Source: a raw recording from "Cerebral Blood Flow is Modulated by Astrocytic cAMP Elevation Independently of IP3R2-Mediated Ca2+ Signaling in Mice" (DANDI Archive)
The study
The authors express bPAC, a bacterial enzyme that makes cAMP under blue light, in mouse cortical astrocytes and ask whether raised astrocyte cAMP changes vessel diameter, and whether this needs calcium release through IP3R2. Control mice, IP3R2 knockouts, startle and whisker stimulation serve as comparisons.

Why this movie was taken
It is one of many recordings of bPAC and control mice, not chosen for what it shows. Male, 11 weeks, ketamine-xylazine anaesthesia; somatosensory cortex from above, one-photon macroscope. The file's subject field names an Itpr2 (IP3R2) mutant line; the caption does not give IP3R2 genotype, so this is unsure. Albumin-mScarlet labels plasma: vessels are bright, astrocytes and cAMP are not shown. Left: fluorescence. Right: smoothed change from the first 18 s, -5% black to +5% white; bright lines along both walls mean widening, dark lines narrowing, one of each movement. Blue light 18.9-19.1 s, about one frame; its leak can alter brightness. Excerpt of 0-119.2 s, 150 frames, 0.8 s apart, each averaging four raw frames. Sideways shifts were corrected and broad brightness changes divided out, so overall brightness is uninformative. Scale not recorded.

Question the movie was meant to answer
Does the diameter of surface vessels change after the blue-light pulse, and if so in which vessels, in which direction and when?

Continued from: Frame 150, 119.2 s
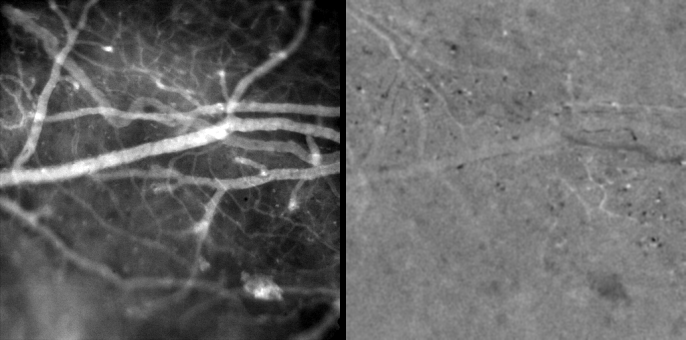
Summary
Pial arteries set their calibre through smooth-muscle tone, which astrocytes can influence; veins collect blood whose plasma content varies by tributary. The thick trunk is probably the artery, because both walls move together across its connected tree, and in step, with no measurable delay between branches at this frame rate. Before light the tree fluctuates by about 1%, and it is already slightly wide at 17.6 s. It then dilates to about 3% above baseline (roughly 25 to 37 s, peak 32.0 s) and returns to rest by 39.2 s. It narrows from 54.4 s, to about 6% below baseline near 64.8 s (11% in a short connecting segment), and relaxes unevenly by 87.2 s. Later swings, near 94.4, 110.4 and 115.2 s, are under 2% and resemble the background. The crossing vessel is probably a vein. Its rapid brightness swings, clearest at 56-60 and 118.4-119.2 s, travel from the far end toward the diagonal, suggesting alternating plasma-rich and red-cell-rich blood rather than dilation waves.

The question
Partly. Diameter does change after light: the probable arterial trunk and branches widen (32.0 s), then narrow (64.8 s), and both phases exceed the pre-light range, the second about fivefold. The probable vein shows no convincing diameter change. A repeat in the same field with a 1 s pulse gave the same order, a 3 to 4% arterial dilation followed by narrowing, on a longer time course, while vessels measurable in one control mouse stayed within about 2%. That supports a light-evoked, two-phase response. It does not prove it: the first widening began before the pulse, another field in the same mouse showed mainly narrowing, the baseline was only 18 s, and vasomotion of about 3% in arteriolar radius occurs spontaneously in other anaesthetised mice (PMC10942987). Artery identity rests on behaviour and shape, and cAMP and IP3R2 involvement cannot be settled here.

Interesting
1. Bright and dark lanes run side by side in the probable vein beyond the confluence (87.2, 119.2 s). Tributaries may deliver blood of different haematocrit that stays unmixed. Fairly confident; fast imaging of labelled red cells and plasma would test it and establish flow direction.

2. The arterial tree moves from dilation to a larger, longer narrowing, and recovery is uneven: at 68.0 s the short connecting segment keeps about a fifth of its peak narrowing, the trunk about 70%. Astrocyte signals can either dilate or constrict arterioles in other preparations (PMC4023041), so one stimulus might do both in turn, with branches differing in tone. Confident of the pattern, unsure of the mechanism; repeated pulses, matched controls, and astrocyte and smooth-muscle calcium imaging would help.

3. A blurred vessel brightens across its width during the dilation (28 s) and darkens during peak narrowing (64.8 s), following arterial calibre closely and without delay. It is probably an out-of-focus arterial branch, which would mean the response extends beyond the sharply imaged tree; a change in blood content is less likely. Moderate confidence; refocusing or two-photon diameter measurement would settle it.

